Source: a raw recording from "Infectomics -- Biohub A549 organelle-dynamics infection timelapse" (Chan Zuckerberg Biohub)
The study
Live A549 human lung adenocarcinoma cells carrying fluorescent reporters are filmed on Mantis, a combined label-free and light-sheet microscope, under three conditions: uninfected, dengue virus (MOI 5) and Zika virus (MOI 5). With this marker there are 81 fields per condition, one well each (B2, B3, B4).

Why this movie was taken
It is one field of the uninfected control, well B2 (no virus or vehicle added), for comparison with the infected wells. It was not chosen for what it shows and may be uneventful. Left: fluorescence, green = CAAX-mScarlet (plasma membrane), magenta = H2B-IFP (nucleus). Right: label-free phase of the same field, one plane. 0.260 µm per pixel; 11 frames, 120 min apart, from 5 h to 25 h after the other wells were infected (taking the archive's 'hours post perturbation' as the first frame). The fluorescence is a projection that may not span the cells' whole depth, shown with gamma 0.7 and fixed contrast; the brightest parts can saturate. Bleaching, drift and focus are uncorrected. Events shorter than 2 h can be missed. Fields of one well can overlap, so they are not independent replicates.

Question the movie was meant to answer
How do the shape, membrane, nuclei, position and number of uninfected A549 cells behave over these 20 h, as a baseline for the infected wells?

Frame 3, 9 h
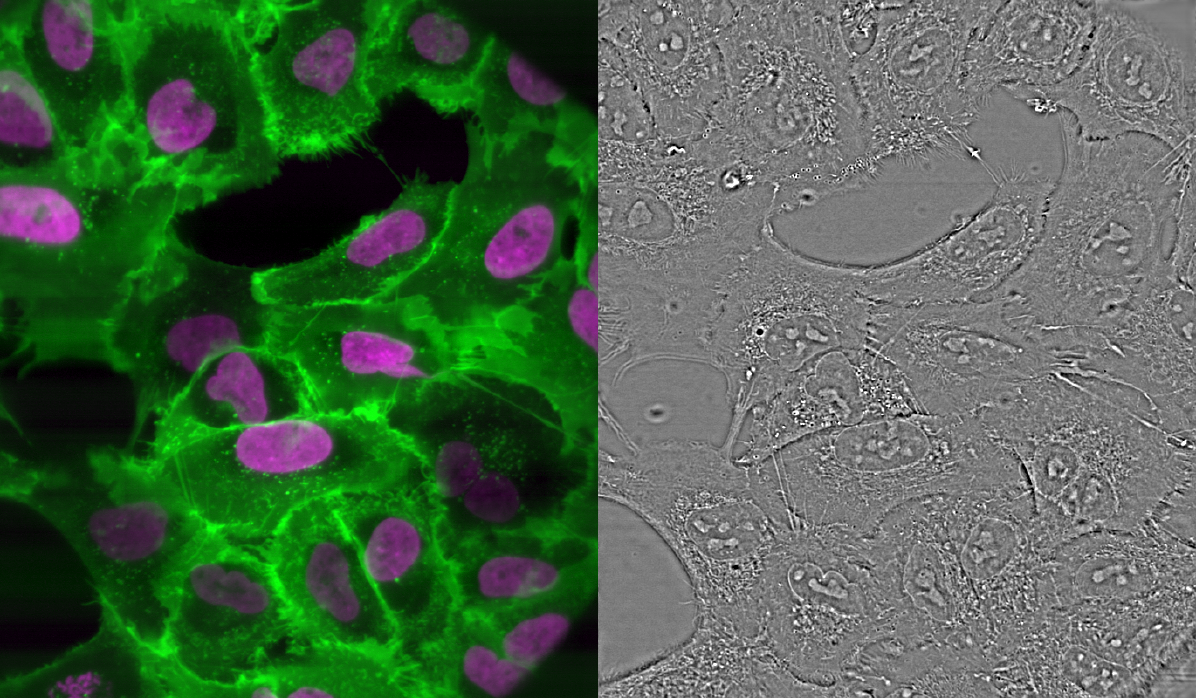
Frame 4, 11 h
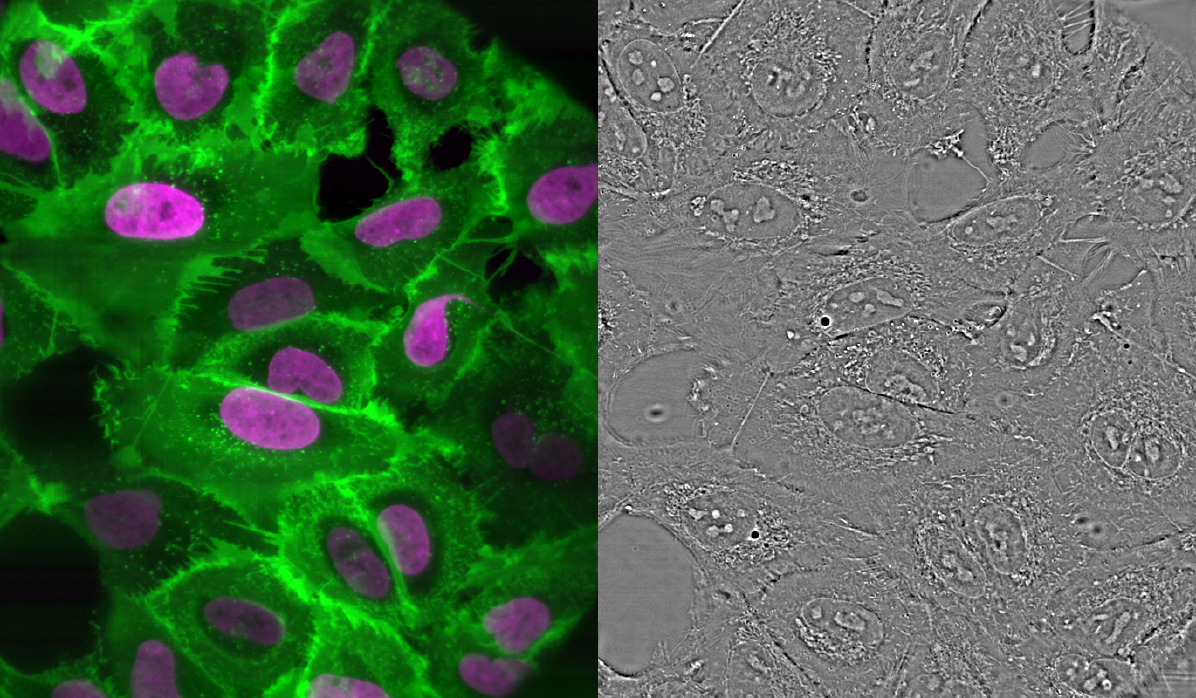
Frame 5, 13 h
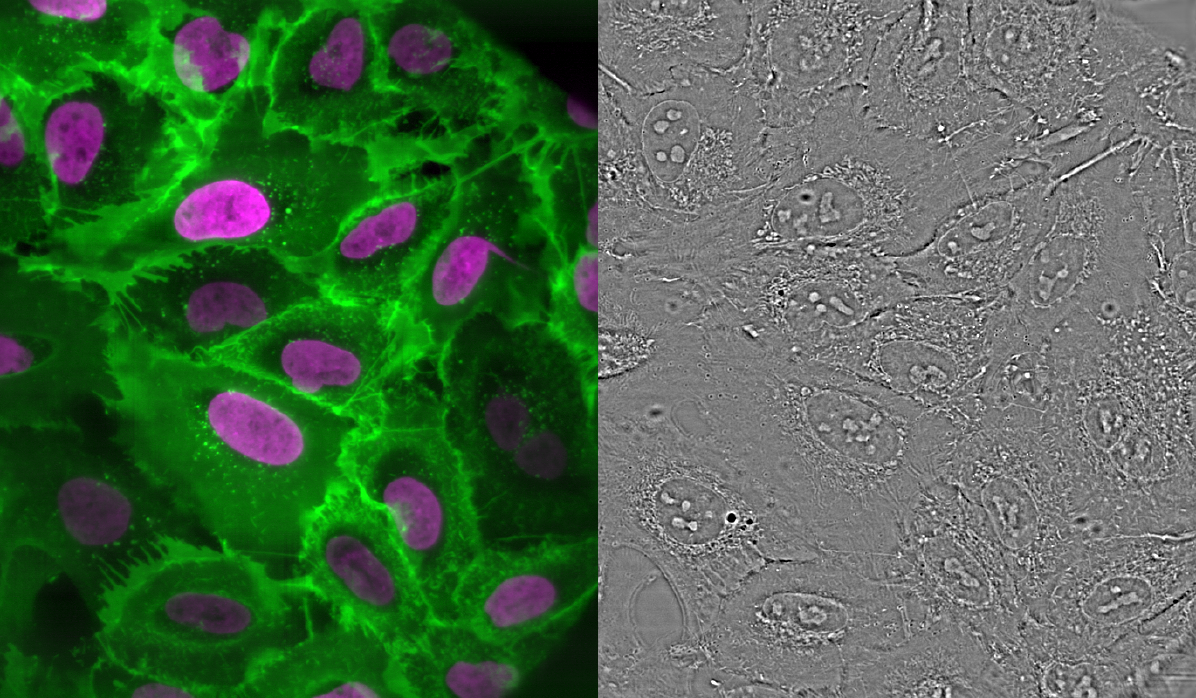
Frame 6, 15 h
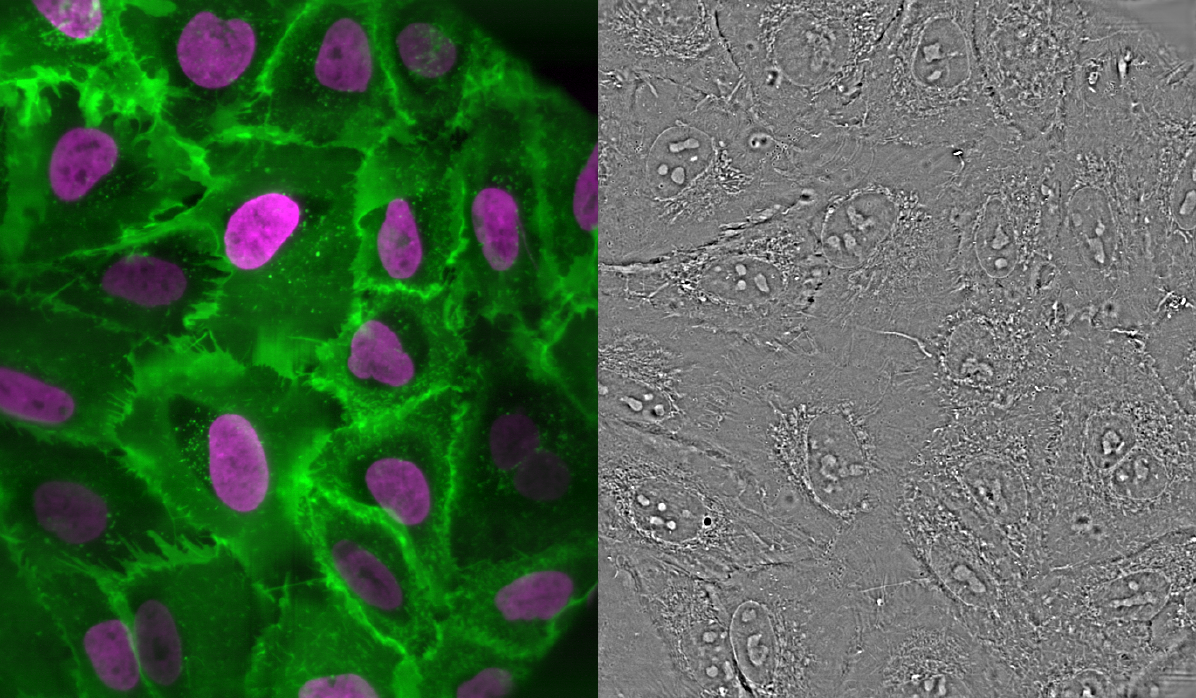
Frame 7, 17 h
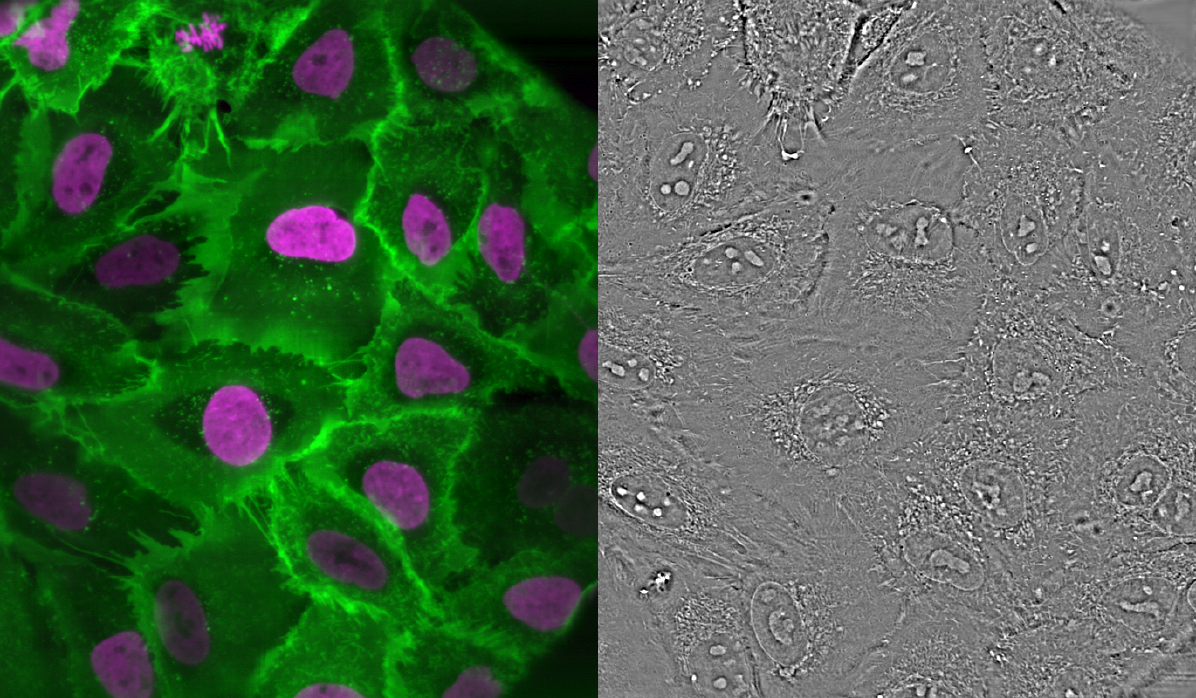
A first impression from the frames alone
A chromatin tail or thread persists about 16 h through turning, migration and sheet closure. Seen: from 9 h one nucleus ends in a point or H2B thread, 40 µm or longer at 9 and 11 h, and the notes follow a tail or thread to 25 h while the broad nuclear point comes and goes. At 9 h the thread runs back toward the side from which the cell probably came, and its length is of the same order as that inferred move, so migration may have drawn it out. Known: chromatin bridges between sister nuclei can persist into interphase and break under actomyosin force. Inference: a bridge, perhaps broken after 17 h, explains a thread that outlives changes in nuclear shape better than repeated squeezing does. The unusual point would be a bridged cell that migrates and exchanges neighbours for most of a cell cycle. The sister end is never resolved, and the link from the 7 h edge nucleus to the 9 h tailed nucleus is probable only, because the bright upright nucleus at 7 h lay close to the same place.

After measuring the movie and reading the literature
A DNA thread ties two migrating cell nuclei
In an uninfected lung cancer cell culture, one nucleus trails a thin DNA thread or tail for 16 hours as its cell moves, and in one image, at 17 hours, the thread runs to a second nucleus, as expected if a division failed to separate the DNA fully.

Three things could not be tested: the z-stack, the field to the right, and the division that would have made the two nuclei sisters. Within those limits, one nucleus carries an H2B-positive thread or tail in 9 of 9 frames from 9 to 25 h, and in 1 of the 9, at 17 h, the thread runs without a gap into a second nucleus. The first reader had not seen that far end.

At 9 and 11 h the thread is at least 42 and 36 µm long and leaves the field; at 19-25 h a tail of 6-14 µm is visible. From 9 to 17 h its contrast is about 3 to 10 times that of parallel lines. Membrane signal leaking into the nuclear channel is an unlikely source: the thread's median is 2.6-2.8 times that of membrane ridges at 9-11 h and 7.6 times at 17 h, although at 9-11 h only about half its points pass the ridges' 95th percentile.

A chromatin bridge explains this best, at about 85%. Projection could have made the single junction by overlap, the partner is cut by the frame edge, and the nucleus is not drawn to a point at 15-17 h. That the nuclei are sisters, and that migration stretched the thread, are inferences.

One dengue pair supports the reading: joined at 7 h, seen from both ends again at 15-17 h, stubs at 19-21 h, none at 23 h. There too the division was not identified, the nuclei differ in total H2B, and the thread went out of view in between, so losing sight of a thread does not prove that it broke. Four other uninfected fields showed none by eye, and the scan's eight hits there were not threads, but the scan missed many known thread frames. A short thread occurs top left in the main movie. One pair in one infected field says nothing about infection.

Whether the main bridge broke is open, about 55 to 45. The tail ends inside the frame at 21 and 25 h, but reaches the edge at 23 h and is long at 25 h.

The biology is known. Umbreit and colleagues (PMC7347108) report bridges with a median lifetime of about 10 h after mitosis that reach hundreds of µm as cells migrate, break under actomyosin force and leave stubs. What is left as new is one spontaneous example in untreated A549 cells, and a practical caution: a tailed nucleus can occur in this uninfected baseline, so one in an infected well need not be a viral effect. The record mentions none of this.

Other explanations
1. Nuclear tail or herniation from squeezing or migration, with no partner (about 10%). For: free-looking end at 21 and 25 h; partner never wholly in frame; junction in 1 of 9 frames. Against: thin thread of 42 µm or more lasting through turns; no gap into a second nucleus at 17 h.
2. Membrane bleed-through or retraction fibre (about 1%). For: coincides with a membrane line at 9 h, and about half the points at 9-11 h lie within the upper range of membrane ridges. Against: median 2.6-2.8 times the ridges at 9-11 h, 7.6 times at 17 h with almost no membrane step.
3. Different nuclei carrying the tail in different frames (under 2%). Against: one chain, one candidate; 2 h steps leave a small doubt.
4. Accidental overlap at 17 h, or DNA debris stuck to the nucleus (about 3%). For: projection; condensed H2B bodies occur elsewhere. Against: smooth thread brightening toward the partner.
5. Within the bridge explanation: unbroken, faint or out of frame after 17 h (about 45%). For: tail reaches the edge again at 23 h and is 14 µm at 25 h, whereas dengue stubs were gone about 4 h after first seen. Against: ends inside the frame at 21 and 25 h.

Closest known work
PMC7347108 (opened, passages; Umbreit et al., Science 2020): nearest. Same: bridges persist into interphase, median lifetime about 10 h after mitosis, reach hundreds of µm as cells migrate, bend, have taut and slack regions, break by actomyosin force and leave stubs. Differs: bridges induced (TRF2-DN, condensin knockdown, ICRF-193, CRISPR), GFP-BAF reporter; on the passages read, RPE-1 and BJ cells. Left as new: only a spontaneous example in untreated A549 cells in a closing sheet; no new mechanism.
PMC8505897 (opened, passages): some bridges reach interphase, most break in mitosis; spontaneous U2OS bridges shown for 24 min.
PMC12528419 (opened, passages): nuclei with bridges are under tension and elongated along the bridge; studied in cytokinesis.
PMC11446916 (opened, passages): drug-induced bridge resolution filmed in PC-3 cells.
PMC7765419 and PMC8160109 (opened, passages): reviews; the first says bridges may persist several hours, both discuss breakage by force and TREX1.
PMC2851613 (abstract only): micronuclei and buds from bridges in HeLa H2B-GFP under hydroxyurea.

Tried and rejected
First bleed-through test compared a local maximum with a mean and was too favourable; repeated with the same operator on both. First ridge scan was swamped by dim nuclei and borders and its output cut off; the cleaner scan has low sensitivity (5 of 9 frames for the known thread; 1 dengue frame) and its 8 hits in B2 fields were not threads. First contrast measure failed at 13 and 15 h because the flanks included nuclei; replaced. Sister matching by total H2B not usable: partner cut by the edge, uneven illumination, brightness drop after frame 1. Dengue pair: the mother was not identified at 5 h, the lower partner's identity at 9-13 h is uncertain, and its two nuclei differ in total H2B (1066 and 1483 at 17 h), which does not favour equal sisters. Middle of the dengue thread at 15 h is not above its null line, so continuity there is inferred. Dropped from the first draft: that the nucleus is pointed in every frame, and contact with an edge nucleus at 13 h.

